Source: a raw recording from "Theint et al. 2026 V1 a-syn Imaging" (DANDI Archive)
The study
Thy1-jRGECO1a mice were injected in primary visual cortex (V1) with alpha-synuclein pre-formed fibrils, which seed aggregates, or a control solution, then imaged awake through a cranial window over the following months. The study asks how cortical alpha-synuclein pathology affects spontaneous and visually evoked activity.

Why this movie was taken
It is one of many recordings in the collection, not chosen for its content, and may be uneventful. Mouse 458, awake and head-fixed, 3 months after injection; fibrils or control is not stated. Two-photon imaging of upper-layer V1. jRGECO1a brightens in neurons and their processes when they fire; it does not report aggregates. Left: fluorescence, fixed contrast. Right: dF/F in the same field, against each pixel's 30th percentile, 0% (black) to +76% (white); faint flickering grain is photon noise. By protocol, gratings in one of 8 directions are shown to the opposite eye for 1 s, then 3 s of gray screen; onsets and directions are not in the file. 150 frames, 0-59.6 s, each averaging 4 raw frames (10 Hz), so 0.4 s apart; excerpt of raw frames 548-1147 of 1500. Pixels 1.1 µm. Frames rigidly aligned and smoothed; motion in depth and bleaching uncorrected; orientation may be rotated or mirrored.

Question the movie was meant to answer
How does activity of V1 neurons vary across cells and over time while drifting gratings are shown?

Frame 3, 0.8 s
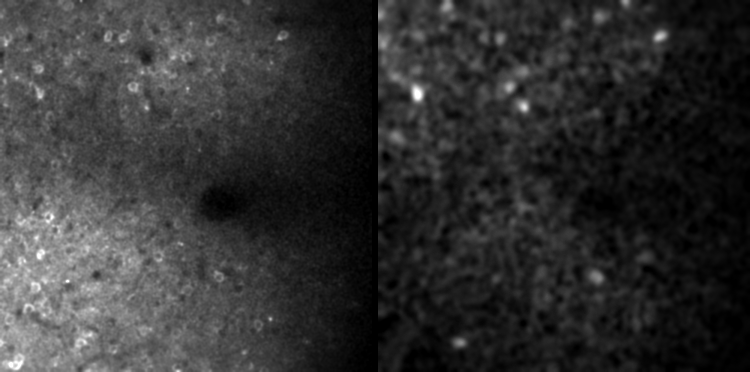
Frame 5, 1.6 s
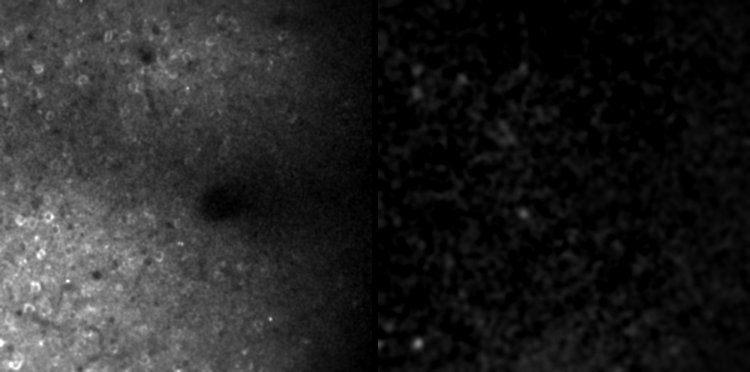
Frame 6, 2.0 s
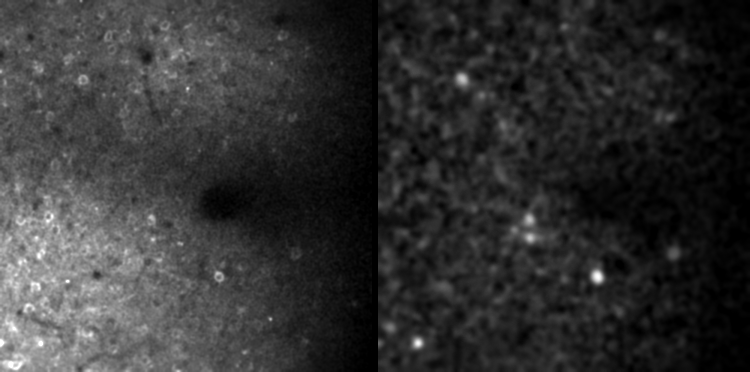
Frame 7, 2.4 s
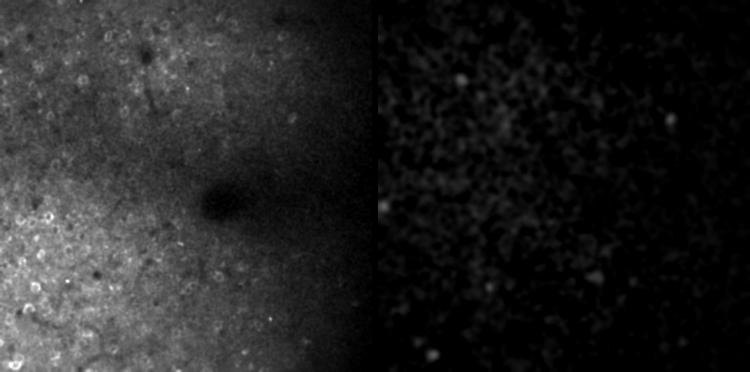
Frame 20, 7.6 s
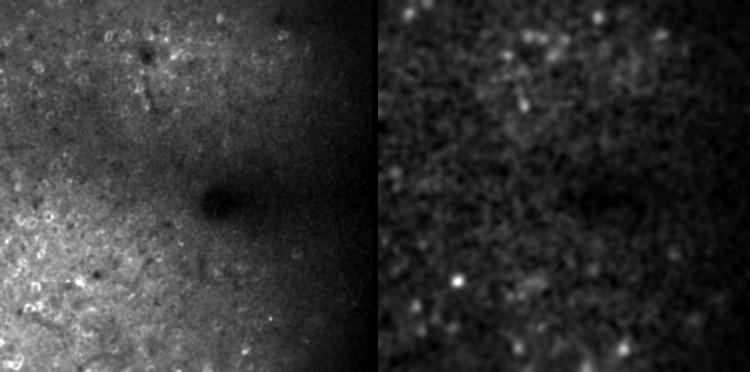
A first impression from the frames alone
Neuropil activity rises before the 4 s light step. The notes place broad neuropil rises at 0.8, 5.2, 8.8-9.2 and 12.4-12.8 s, and the added light at 1.2-1.6, 5.6, 9.6 and 13.2-13.6 s. The calcium rise therefore tends to lead the light by about one frame. The light lasts about 0.8 s, close to the 1 s grating. If the light marked the grating itself, V1 input would be rising before the stimulus, as in anticipation of a strictly regular event. The simpler reading is that the light marks a later event, such as the return to gray or a passing bar, so the rise is an ordinary onset response. Either answer changes how onset, offset and expectation responses are assigned throughout the recording.

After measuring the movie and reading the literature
Brain activity before screen light: no anticipation shown
In one mouse, visual cortex activity on average peaked shortly before a faint flash that appears every 4 seconds, but the early rise was present in only 9 of 15 flashes, and because nobody knows which moment of the stimulus the flash marks, this does not show that the cortex anticipates the picture.

The question was whether visual cortex neuropil brightens before a 4-second step of added light, and whether that could be anticipation of the grating. The decisive test, the stimulus log, is not available, so what follows is timing against a light of unknown meaning, in one movie of one mouse.

The light is real. The dark vessel and unlabelled right edge gain about 10-16 raw units at phases 1.2 and 1.6 s of each 4 s, in 15/15 cycles at the edge. It is nearly uniform over dark tissue, so screen light is the likely source (inference). Its length fits 0.70-0.75 s here and 0.65 s in mouse 341; a steady 1 s pulse fits worse in every trace, including areas with almost no display clipping. A grating of changing brightness could still give a shorter pulse.

The neuropil also follows the 4 s cycle, highest at 0.8-1.2 s and lowest at 2.8 s after removing the light (p=0.0005). Local contrast of active sites, in which uniform light cancels, peaks at the same phases (p=0.007). On average activity does come first: the fundamental leads by 0.95 s, in both halves, in neuropil and somata, and the average rise is there without light subtraction.

The one-frame lead is not reliable from cycle to cycle. The 0.8 s rise is positive in 9/15 cycles (p=0.15). It is +7.8% in the first seven and -0.8% in the last eight, a borderline difference once the choice of split is allowed for (p=0.05). The four events the reader listed all lie in the first 13 s, and neuropil peaks occur at many other times.

Of five other movies, one could test the lead. Mouse 341 shows none, but its interval is too wide to exclude one. The black-screen movie of the same mouse has neither 4 s signal.

Processing: four-frame averaging gives 0.4 s bins, so a lead of one bin is at the limit; it cannot create the ordering of bins by itself. Light subtraction can shift the peak earlier by up to 0.3 s. Motion in depth remains uncorrected. The excerpt starts about 55 s into the recording, so no learning claim is possible.

The best reading is an ordinary stimulus-locked response, with burst activity perhaps adding to it, against a light that is not a marker of grating onset. In a strictly periodic series a 1 s lead is also a 3 s lag. Anticipation is neither shown nor excluded. Pre-stimulus ramps in passive series are known and have been attributed to relaxation from the previous stimulus and occur without training. The source paper was not readable.

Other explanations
1) Chance alignment of spontaneous or arousal-linked bursts with early pulses, adding to weak locking (18%). For: 9/15 cycles, rise confined to the first half, many bursts at other phases. Against: locking p=0.0003 and 0.0013 in the two halves; 31 locked sites against 2 expected.
2) Subtraction artefact (3% for the whole effect). For: the fundamental peak moves from 0.91 to 0.61 s as the subtraction factor goes from 0 to 1.5, and the light estimate dips at 0.8 s. Against: with no subtraction the average still rises at 0.8 s and peaks at 1.2 s; local contrast agrees.
3) True anticipation of the grating (5%). For: average lead, fixed interval. Against: 9/15 cycles, not seen in 341 (weak test), light length unlike the grating. The needed test, jittered or omitted gratings with a log, cannot be run.
4) Focus or motion in depth (4%). For: fine-structure correlation covaries with neuropil, r=-0.35. Against: that correlation differs by only 0.01 across phases; residual shifts 0.17-0.23 px.

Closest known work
Nearest: PMC13496207 (passages opened): passive repeated audiovisual stimuli, two-photon imaging of visual and parietal cortex; pre-stimulus ramps occur in naive animals and are attributed to relaxation from the previous stimulus, not prediction. Same: apparent pre-event activity in a regular series. Differs: stimulus times known, cells rather than neuropil.
PMC10849505 (passages opened): L2/3 mouse V1; a population ramps toward the end of the 800 ms gray period, present at baseline and not significantly changed by training. Differs: sequences, known onsets.
PMC5519560 (passages opened): V1 neuropil responses to gratings, more reliable than somata (abstract). Differs: known onsets; the passages read do not mention light leak.
Left as new: nothing established beyond a technical note on the light pulse in this dataset.

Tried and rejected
Per-frame spatial regression into additive and multiplicative parts gave anticorrelated errors, so dark-tissue light and local contrast were used. The 'hole' area in checks's first plot missed the vessel; corrected in a check. Effective duration 0.59 s was biased low and is replaced by the square-pulse fit. Soma rise events favoured 0.8 s but not significantly (p=0.16). Steepest-rise timing per cycle was scattered over phases 0.4-2.0 s. I withdraw two arguments of the first draft: that the lead disappears altogether (the fundamental lag persists) and that a learned expectation should not fade (the excerpt is not the start of the run).

